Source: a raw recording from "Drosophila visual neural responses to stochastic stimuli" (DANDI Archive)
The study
The authors image neurons of the motion-detection circuit in the optic lobe of living fruit flies viewing visual stimuli. They alter ion channel expression in single cell types to ask how the timing of excitatory and inhibitory inputs affects the speed tuning of the direction-selective T4 and T5 cells.

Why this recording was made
It is one of many and was not chosen for what it shows. It comes from a female control fly with no manipulation listed; others in the set have RNAi against the calcium channel cacophony in CT1. The inhibitory amacrine cell CT1 carries GCaMP6f (brighter when calcium rises), imaged by two-photon at 930 nm. The label includes "Lobula", but the exact region in view is not confirmed. There is one grey fluorescence panel. The clip runs 0 to 59.69 s (195 frames, about 0.31 s apart, each averaging 4 raw frames at a stated 13 Hz), so faster changes are blurred. It is an excerpt of a longer recording; what stimulus was shown, and when, is not stored. Scale and orientation are unknown. Frames appear already motion-corrected, which can leave black margins and jumps; bleaching is uncorrected, contrast is fixed, and stripes or uniform flicker are probably stray stimulus light.

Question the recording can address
Does CT1 fluorescence change during the clip, and if so where, when and how uniformly?

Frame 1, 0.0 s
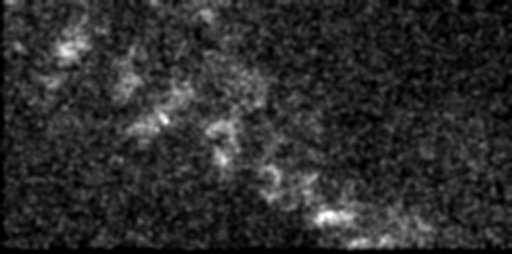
CT1 is holding a dim, uneven GCaMP6f signal, brightest in separate patches strung along a diagonal band of neuropil, some of them curled around darker centres. These are probably its column-by-column terminals, with the dark spaces filled by unlabelled partners such as T5 dendrites if this is the lobula, as the label suggests. A single frame cannot show whether a bright patch has more calcium, more indicator, or more membrane in focus.

From other work, each optic lobe has one CT1, a GABAergic amacrine cell that sends a terminal into nearly every column of medulla layer 10 and lobula layer 1. Thin neurites isolate these terminals electrically, so one cell acts as hundreds of local units. Medulla terminals respond to brightening and inhibit T4; lobula terminals respond to darkening and inhibit T5. Depolarisation opens voltage-gated calcium channels, cacophony among them, and the calcium entering drives GABA release. That delayed inhibition, set against excitation, helps shape T4 and T5 direction and speed tuning.

This control fly should have its normal channels. The clip can test whether patches brighten independently, in sequence, or together. Local changes would fit compartmental signalling, whereas a uniform flash could be stray stimulus light.

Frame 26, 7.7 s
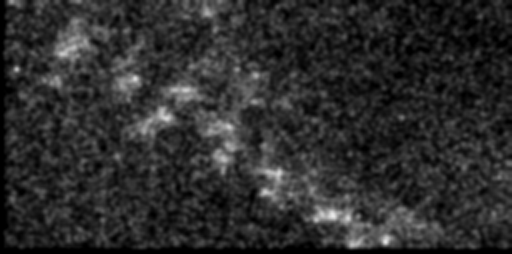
CT1 stays near its baseline over these first 7.7 s: the same terminals remain lit in the same places along the band, with no shared rise and no brightening passing from column to column. That persistence suggests the patchiness is mostly anatomy and indicator content, perhaps with steady differences in resting calcium, rather than a passing response.

The best candidate for a local change is the lower tip of the hook-shaped terminal midway along the band. It stays bright through about 5 s, then looks weaker at 6.5 and 7.7 s, while the large terminal further down the band changes little. Calcium may have fallen there as channels closed and pumps cleared it, but a slight focus shift or photon noise could do the same in so dim a signal. A neighbouring spot stands out only at 5.2 s, too briefly to count as a response.

Without stimulus timing, this quiet could mean no effective stimulus or responses too small or brief to resolve.

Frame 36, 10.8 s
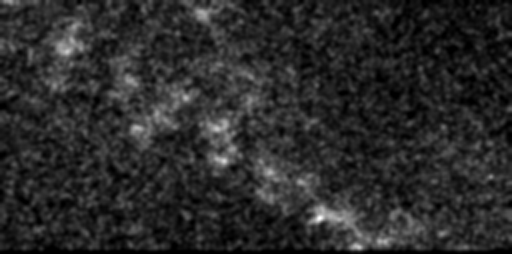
CT1 still shows no sustained or shared calcium rise: the same terminals stay lit along the band, and none brightens in sequence with its neighbours. The hook's lower tip is bright at 8.6 s, weak at 9.2 s, bright again at 9.8 and 10.2 s, and weaker at 10.8 s. The fall suggested in the last note was therefore not lasting, and now looks more like part of this flicker.

GCaMP6f could follow small local calcium transients on this timescale, and electrically isolated terminals could produce them independently. However, the swings are no clearer than the frame-to-frame noise, so they do not establish a response.

At 10.8 s terminals along the whole band dim together, by about a fifth on average, after a smaller dip at 10.5 s. The sideways position is the same in these two frames and the patches keep most of their contrast, so sideways movement or blur is a poor explanation. A brief drop in calcium, for example as a shared excitatory drive pauses, is possible; so is a small shift in depth that takes the band partly out of the imaged plane. A real fall in calcium should recover over several frames, with the terminals keeping their shapes.

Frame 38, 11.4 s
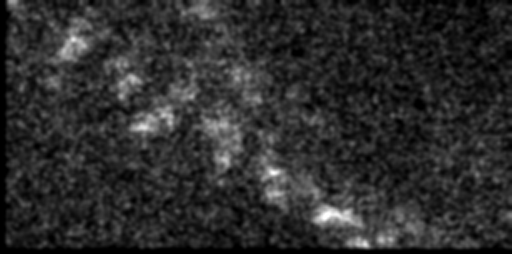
CT1's terminals recover from the shared dimming within 0.6 s: averaged along the band, they are about a tenth below their usual level at 11.1 s and back to it by 11.4 s, although the upper-end terminal lags. So brief a dip gives little support for a coordinated fall in calcium, though a short pause in drive cannot be excluded. The image margins shift as the signal returns, so brain movement in depth remains a candidate.

Further down, the terminal just below the hook gains a compact bright spot by 11.4 s, and the large terminal beyond it looks brighter and broader, while the hook becomes more diffuse. Channel opening in a few isolated terminals could produce such a local rise. However, these terminals change outline as well as brightness, whereas a calcium rise alone should mostly brighten the same shape. A slightly different slice through them is therefore likelier; a real response should outlast the movement.

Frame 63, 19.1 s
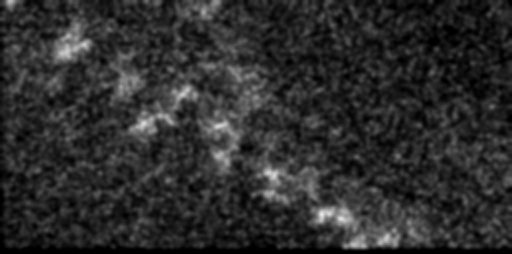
CT1 still holds near baseline, with the same terminals lit along the band and no shared rise or column-to-column sequence. The possible rise at 11.4 s fails the test of persistence: the bright spot just below the hook blurs by 13.8 s and is compact again at 16.6 s, while the large terminal further down stays level within noise.

The terminal just below the hook is the most persistent local candidate. It averages about a fifth above its usual level from 16.6 to 18.8 s, while most other terminals do not follow. Local channel opening could do this in an electrically isolated terminal, but drifts of similar size occur elsewhere in the quiet record, so a slightly different slice is at least as likely. The hook's tip forms a compact spot at 13.8 s while the rest of the hook is faint, yet its total signal is not raised from 13.8 to 16.6 s; its light is redistributed rather than increased. The small terminal above and to the side of the hook also alternates between compact and diffuse, out of step with its neighbours. Such independence is compatible with compartmental signalling, but does not demonstrate it.

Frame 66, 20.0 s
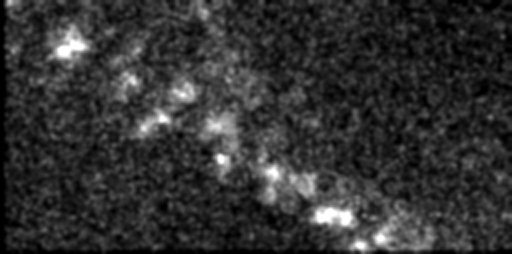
CT1 shows its first shared brightening of the clip, very probably a calcium rise in many terminals at once. From 19.1 to 19.7 s the band stays near baseline; by 20.0 s every terminal in view has brightened, by about half on average. The neuropil beside the band stays dark, which argues against uniform stray light.

A stimulus reaching many columns could depolarise these terminals together, opening calcium channels and promoting GABA release. Electrical isolation does not prevent this, since isolated units can share an input. The rise is uneven: the terminal just below the hook and several small ones gain about two-thirds, the hook's upper part about 40% and its tip only about a quarter. The tip looks brightest because it was already bright at rest. Faint outlines around dark centres also appear near the terminals below the hook. Any column-to-column order is hidden within about 0.3 s.

The margin shifts slightly in this frame, but the patches become brighter without becoming sharper relative to their brightness, so refocusing is unlikely to explain the rise. A calcium response should continue over several frames, then decay as calcium is cleared.

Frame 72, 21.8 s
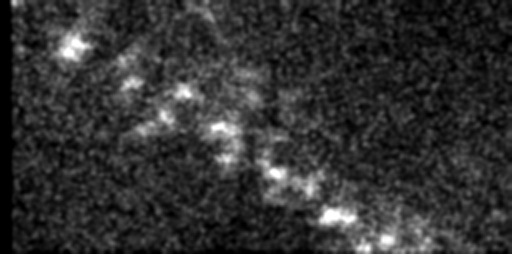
CT1's shared brightening outlasts a single frame, which makes a calcium rise in many terminals the best explanation. It peaks at 20.3–20.6 s, about 60% above rest averaged over terminals, begins to fade by 20.9 s and has lost more than half of the gain by 21.2 s, while the surrounding neuropil stays dark. The hook's upper part gains more than its tip, by over 80% against a third at 20.3 s, and a limb joins the two at 20.3–20.6 s, as expected if calcium rises through one folded process whose tip already holds much indicator.

A rise lasting about a second and then falling suits brief channel opening followed by calcium buffering and extrusion, at a speed GCaMP6f can report. GABA release would probably rise with it, but is not measured here.

Before reaching baseline, CT1 brightens again: the terminals recover from about 24% above rest at 21.2 s to 31% at 21.5 s and 42% at 21.8 s. The patches blur at 21.5 s as the margin widens, yet their total signal is already climbing, so movement alone is a poor explanation. A second, smaller calcium entry is likelier. Without stimulus timing, the trigger remains unknown.

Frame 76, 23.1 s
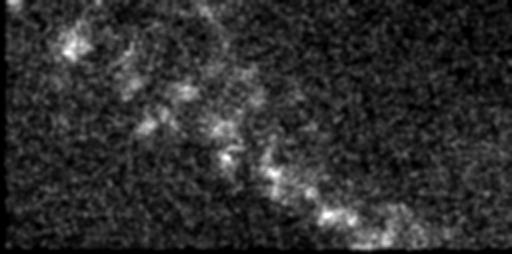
CT1's terminals settle back toward baseline after a second, weaker calcium rise. Averaged over the band, the signal falls steadily from about 42% above rest at 21.8 s to 31% at 22.2 s, 20% at 22.8 s and 12% at 23.1 s. So gradual a decline shared by many terminals fits calcium being cleared over about a second after a brief renewed entry. Two rises so close together could reflect repeated input, or one input with an interruption, but that is a guess without stimulus timing.

The terminals do not fall alike. The upper-end terminal loses nearly half of its gain by 22.5 s, whereas the one just below the hook and the large one further down keep most of theirs until then. The hook's upper part fades through 22.8 s while its tip stays compact and bright through 23.1 s. The tip barely took part in the second rise, so its glow is probably mostly resting signal; either it belongs to a separate terminal, or it holds more membrane and indicator. The margins keep drifting, so small differences between terminals may also come from movement. No column-to-column order is visible in the decline.

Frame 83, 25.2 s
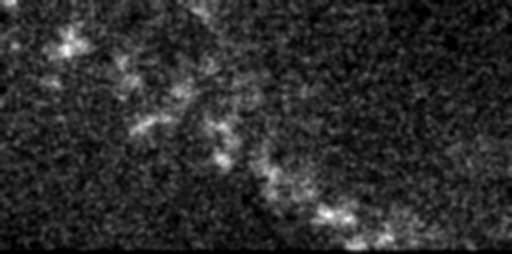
CT1 finishes its decline from the shared response, with no new rise across the terminals and no column-to-column sequence. Averaged over the band, a residue of roughly 12–18% above rest persists through 24.3 s and is gone by 24.6 s. The residue is spread over most terminals, including the upper-end one, the one just below the hook and the large one further down, so slow calcium clearance or weak continuing input is likelier than flicker. Individual terminals still swing from frame to frame: the one just below the hook loses its compact bright spot by 23.7 s, partly regains it at 24.6 s and is diffuse again by 25.2 s.

In the hook, the upper part brightens again at 23.4–23.7 s and a faint limb links it to the tip in several frames, most clearly at 23.7 and 24.6 s. That weakens the last note's suggestion of two separate terminals and favours one folded process partly leaving focus, although overlapping neurites remain possible. The tip's persistent brightness may then reflect more membrane or indicator there rather than independently sustained calcium.

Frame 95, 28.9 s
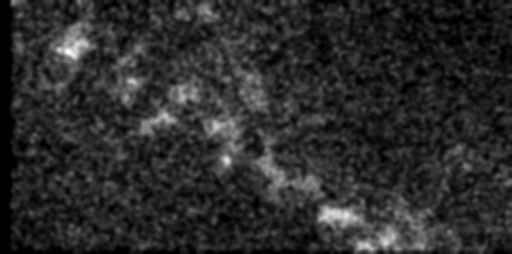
CT1 stays near baseline, with no shared rise or column-to-column sequence. The upper-end terminal and the large one further down remain bright at much the same level, so their steady glow probably reflects resting calcium and dense indicator-filled membrane rather than continued activity. Nothing like the 20.0 s response has recurred, so the input behind it was not followed by another effective one here, although its source remains unknown.

The small terminal above and to the side of the hook becomes compact at 27.7–28.3 s, while the hook's tip weakens at 28.3 s. Independent calcium changes could do this, but both differences are within the earlier flicker.

The faint patch beside the upper-end terminal shrinks by 26.5 s, returns at 27.1 s, then gives way to a possible faint ring around a dark centre at 28.9 s, as the margin shifts. A new slice through thin CT1 processes, perhaps wrapped around an unlabelled partner, is likelier than a calcium change.

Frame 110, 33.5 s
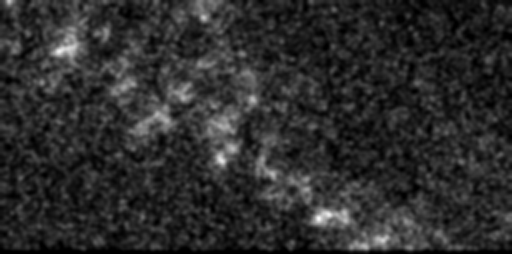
CT1 stays near baseline, without a repeat of the shared rise at 20.0 s or any column-to-column sequence. The closest thing to a joint change is that the upper-end terminal and the hook's tip are both brighter at 29.5 s and again at 32.0 s, with the tip weaker in between at 31.4 s. Small calcium transients driven by a shared input could do this, but the large terminal further down does not clearly join in. Two matches among noisy frames are too few to show coupling.

The upper-end terminal also switches between a compact bright spot and a broader patch, ending dimmer by 32.6–33.5 s. Calcium may be slightly lower there, but the margin keeps shifting, so a changing slice through the terminal is at least as likely.

The possible ring beside that terminal is not evident from 29.5 s onward, so my suggestion of CT1 processes wrapped around a partner was weak; it may have been noise.

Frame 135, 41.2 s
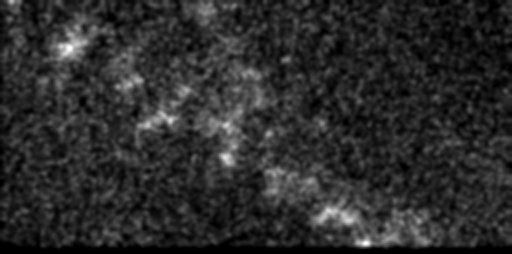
CT1 drifts gently up and then down as a whole, without a rise like that at 20.0 s. Averaged over the band, the terminals are about 10% above their usual level from 35.7 to 36.9 s and about 10% below it by 41.2 s. The gain at 36 s is shared by the upper-end terminal, the hook's tip and most of the small terminals. A weak shared input followed by its withdrawal could do this, but the swing is many times smaller in contrast to the noise of each terminal than the response at 20.0 s, and slow movement in depth could produce it too.

On top of this, the hook's tip gives the largest single-frame local brightening of the stretch, about 40% at 34.8 s, and is bright again at 36.0 s; it weakens from 37.5 s, is faint at 40.0 s and partly recovers by 41.2 s. Local channel opening followed by calcium clearance could do this in an isolated terminal. However, the hook's upper part stays diffuse while the tip is brightest, then looks strongest at 38.8 s as the tip fades. A changing slice through one folded process explains that exchange at least as well, and the margins shift in the later frames. A calcium rise in the tip alone is therefore not established.

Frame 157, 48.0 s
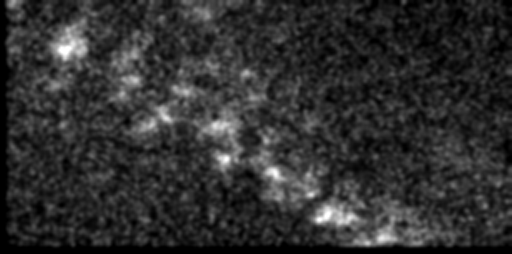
CT1 may be starting a second shared calcium rise at 48.0 s, the best candidate since 20.0 s. After a dimmer stretch from 46.8 to 47.7 s, most terminals brighten: the hook and its tip, the one just below it, the large one further down and the small ones between are all up, by about 20% on average, while the neuropil beside the band stays dark. The upper-end terminal is also bright, but it had already brightened at 46.2–46.8 s, dipped, and recovered by 47.7 s, so it is the weakest evidence for a new response. Faint CT1 signal also outlines dark centres, most clearly between the hook and the terminal below it, probably where unlabelled partners sit.

A shared input opening calcium channels in many terminals would fit. The left margin is similar at 45.8 s, when the group is less bright, so sideways position alone is a poor explanation, but depth could still differ. The rise needs to persist.

Before this, CT1 only flickers: the terminal below the hook turns compact at 42.5, 43.4 and 45.8 s and diffuse between. The hook's upper part and tip are bright together at 42.5–43.4 s, so their earlier exchange was not a consistent pattern.

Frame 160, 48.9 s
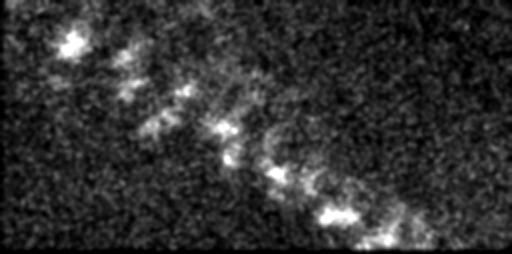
CT1's second shared brightening persists and strengthens, making a calcium rise in many terminals the best explanation. Averaged over the band, it climbs from about 20% above rest at 48.0 s to 40% at 48.3 s and 55% at 48.9 s. The terminal just below the hook nearly doubles its signal, the upper-end terminal reaches its brightest, and the small terminals between it and the hook also stand out by 48.9 s. The neuropil beside the band stays dark, which argues against stray light.

The response at 20.0 s gained most of its height within one frame and was fading after about 0.9 s, whereas this one is still growing. Input that builds up or repeats, keeping calcium entry ahead of clearance, would fit the slower ramp. No column-to-column order is visible.

A thin curved process above the terminal below the hook emerges at 48.6 s and is clear at 48.9 s, bordering a dark space. It is probably a fine CT1 neurite made visible by rising calcium. The margin shifts at 48.9 s, but the patches brighten without becoming sharper relative to their brightness, so refocusing is unlikely to account for the rise.

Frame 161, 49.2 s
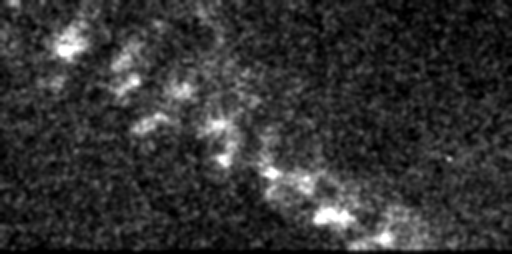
CT1's shared calcium rise is at its height at 49.2 s, about 1.2 s after it appeared, averaging about 60% above rest, close to the peak of the first response. It has stopped growing together: the large terminal further down holds level, while the upper-end terminal and the one just below the hook lose some of their gain. Calcium entry may now be roughly balanced by clearance, with the balance differing between terminals.

Other parts of CT1 gain signal: the small terminal between the one below the hook and the large one roughly doubles its resting level, and faint processes more fully border the dark spaces around it. The hook's limb now joins its upper part to its tip, again favouring one folded process. Local calcium differences could contribute, but the band has shifted slightly, so a somewhat different slice may add to them.

The thin curved process looks more broken in this frame, but signal remains along its course above the terminal below the hook. Because it is so faint, noise can break its outline, so a fine neurite lit by calcium remains the better reading.

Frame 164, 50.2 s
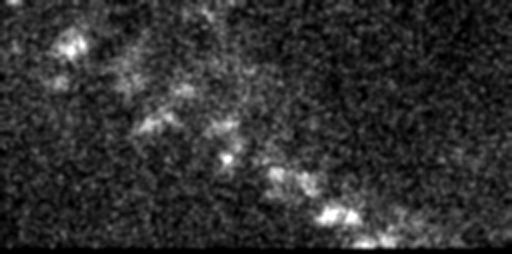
CT1's second shared calcium rise is now subsiding, unevenly, about 2 s after it appeared. Averaged over the band, it falls from about 60% above rest at 49.2 s to 34% at 49.5 s and 23% at 50.2 s. The terminal just below the hook loses its intense spot by 49.5 s and stays dimmer through 50.2 s. The hook's upper part and the small terminals near the upper end of the band fade nearly to rest, the upper-end terminal loses about half its gain, and the large terminal further down loses about a third and remains clearly bright. Calcium clearance probably now exceeds entry in many terminals, as expected if the shared drive is ending, and GABA release would probably fall too.

The faint processes bordering dark spaces below the hook also weaken by 50.2 s. Thin neurites can clear calcium quickly, but their weak signal would also be the first to sink into noise.

The hook's tip stays compact and bright as its limb fades. Much of the tip's glow is present at rest, and it too loses part of its gain, so slower clearance there is not established. The image's sideways position is steady through these frames, so the overall decline is not caused by sideways movement. No column-to-column order is visible in the decline.

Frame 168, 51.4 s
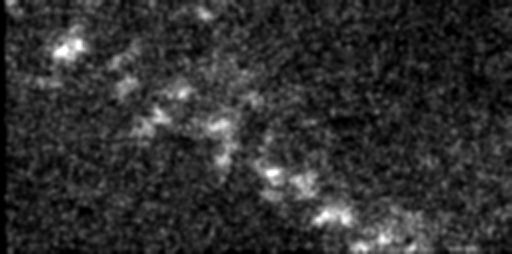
CT1's second shared calcium rise does not re-form, but its decline is neither complete nor uniform. The large terminal further down is only slightly dimmer by 51.4 s and the upper-end terminal stays bright, so some of their signal may be residual calcium, although both also glow steadily at rest. The terminal just below the hook moves the other way, regaining a compact bright spot from 50.8 s. A small local calcium entry could do this in an isolated terminal, but its neighbours do not follow and this spot has come and gone before, so focus is at least as likely.

The hook's tip, which stayed bright as its limb faded, broadens at 50.5 s and weakens by 51.1–51.4 s. At 51.1 s a continuous curve joins it to the upper part, further supporting one folded process. The upper part is then stronger at 51.4 s, as the margin shifts. This redistribution suggests a changing slice through the process, weakening the case for slower calcium clearance at the tip.

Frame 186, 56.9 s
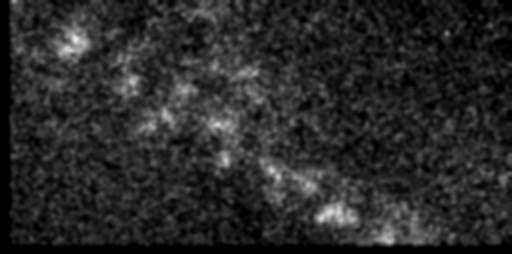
CT1 returns to baseline for most of the band, completing the decline of its second shared calcium rise by about 53 s. The upper-end terminal and the large one further down, still bright at 51.4 s, are both near rest by 52.6–53.2 s, as is the terminal just below the hook. The fall from the peak takes nearly 4 s. GCaMP6f usually decays faster than this, so weak continued input may have slowed it.

Not every terminal follows. The small terminal between the one below the hook and the large one stays roughly half brighter than before the rise through 54 s, and is still about a third brighter near 57 s, while the hook's tip and the patch just beneath the terminal below the hook sit about a fifth below their usual level. Calcium lingering in one isolated terminal could do this, but opposite changes in close neighbours fit a lasting change of imaged slice better.

A brief, smaller joint brightening appears around 55.1 s, about a quarter above rest on average: the hook's tip, the terminal just below it and the large terminal become brighter, while the upper-end terminal changes little. By 56.0 s the tip and the large terminal are weaker, and by 56.9 s all are near rest or diffuse. A brief input to part of the band could do this, but outlines sharpen as it appears and the margins shift throughout, so movement is at least as likely. No column-to-column order is visible.

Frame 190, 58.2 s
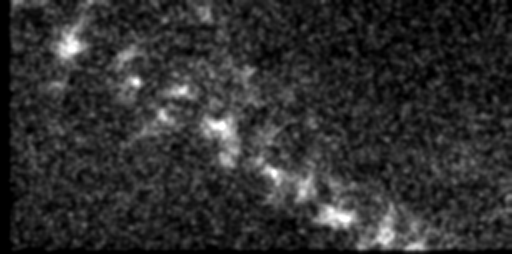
CT1 is probably beginning a third shared calcium rise. Its terminals are near baseline and diffuse at 57.5 s. By 57.8 s the upper-end terminal, the one just below the hook and the large one further down are brighter, and by 58.2 s the hook's upper part and several small terminals toward the upper end stand out too. The neuropil beside the band stays dark, as in the rises at 20.0 and 48.0 s, so stray light is again a poor explanation. A shared input opening calcium channels across many columns would fit.

The rise is uneven: the hook's upper part becomes much brighter than its tip, with a broad limb joining them, which again supports one folded process. Outlines sharpen and the lower margin shifts from 57.8 s, so refocusing may contribute. Two frames are too few to settle this; a calcium response should persist after the position steadies. No column-to-column order is visible.

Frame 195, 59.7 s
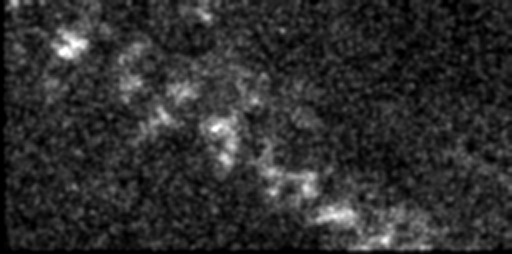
CT1's third shared brightening persists, so a calcium rise in many terminals is now the likeliest explanation. It climbs for about a second to a peak near 58.8 s, some 45% above rest averaged over terminals, more like the ramp at 48 s than the abrupt step at 20.0 s. The terminal just below the hook and the large one further down stay bright through about 59.1 s, then are dimmer by 59.7 s, while the upper-end terminal remains bright. Calcium clearance is probably overtaking entry at different rates across the band. The hook's tip gains little, and the slice has shifted since the second rise, so some of this unevenness is probably not calcium. The clip ends before a return to baseline.

A thin process above the terminal below the hook is visible again at 58.5–59.1 s, near where one emerged at 48.9 s. This recurrence during a second rise supports a real fine CT1 neurite.

Overall, CT1 shows three shared rises, near 20, 48 and 58 s, with no resolvable column-to-column order. Shared drive to otherwise isolated terminals would fit, but without stimulus timing its source remains unknown, and independent local signalling is not demonstrated.

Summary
CT1 is an amacrine cell whose terminals, one per column, contact T4 and T5 (PMC6338461) and release GABA that helps shape their tuning. From other work, thin neurites isolate these terminals electrically; those in the lobula respond locally to darkening and decrease to brightening (PMC8371135). In this control fly, GCaMP6f lights a band of patches, probably terminals, that stay in place throughout, so much of the patchiness is probably anatomy and indicator content.

For the first 19.7 s CT1 stays near baseline, apart from flicker and one brief shared dip at 10.8 s. By 20.0 s all terminals in view brighten within one frame, peaking about 60% above rest; a smaller rise of about 40% follows at 21.8 s before the first has decayed, and the signal is back to baseline by 24.6 s. A long quiet period holds only slow swings of about 10%. A second rise ramps up from 48.0 s, peaks at 49.2 s near 60%, lingers around 25% until about 51.7 s and is near baseline by 53 s in most terminals. A third ramps up from 57.8 s, peaks near 45% at 58.8 s and is fading when the clip ends. Shared input opening channels in many columns would explain these rises, but calcium entry and GABA release were not measured separately.

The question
Yes: CT1 fluorescence rises clearly three times, at 20.0–20.9 s (with a second peak at 21.8 s), 48.0–49.5 s and 57.8–59.4 s, against quiet frames such as 19.1, 33.5 and 57.5 s. The rises span the band. They are shared but uneven: the terminal below the hook, the small ones beside it and the hook's upper part gain most, while the hook's tip, bright at rest, gains least. Neighbouring neuropil stays dark, so stray light is unlikely. The patches brighten without sharpening, and quiet-period brightness does not follow sideways shifts, so refocusing is a poor explanation, though changes of slice affect individual terminals, especially after 50 s. Onset order within 0.3 s, independent local responses and the trigger cannot be determined. One control fly says nothing about cacophony.

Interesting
1. The shared rises are about 28 and 10 s apart. In a clip from another control fly, the band's terminals brighten and dim together about every 10 s, as a repeating stimulus might produce; no such rhythm is clear here, so stimuli or internal drive such as arousal both remain possible. I am confident of the rises, not of their cause. Stimulus timestamps, darkness recordings and tracked behaviour would separate these.

2. The rises differ in shape: the first steps up within about 0.3 s, whereas the second and third ramp over about a second, and the second takes nearly 4 s to fall. The input may have been abrupt once and gradual or repeated later. Confidence in the difference is fairly high, in the explanation low. Raw-rate imaging aligned to the stimulus would test it; a GABA sensor could show whether release follows.

3. Some CT1 processes curl around dark centres, including the hook, whose tip and upper part are often joined by a limb, and a thin process that shows best during rises. CT1 may wrap a partner's neurites, perhaps placing inhibition around them. In electron microscopy, lobula CT1 terminals pack tightly with Tm1, Tm2 and Tm9 terminals (PMC6338461), so these could also fill the dark spaces. The hook as one folded process is fairly likely; wrapping is a guess. Co-labelling T5 or Tm9, plus comparison with the connectome, would test it.

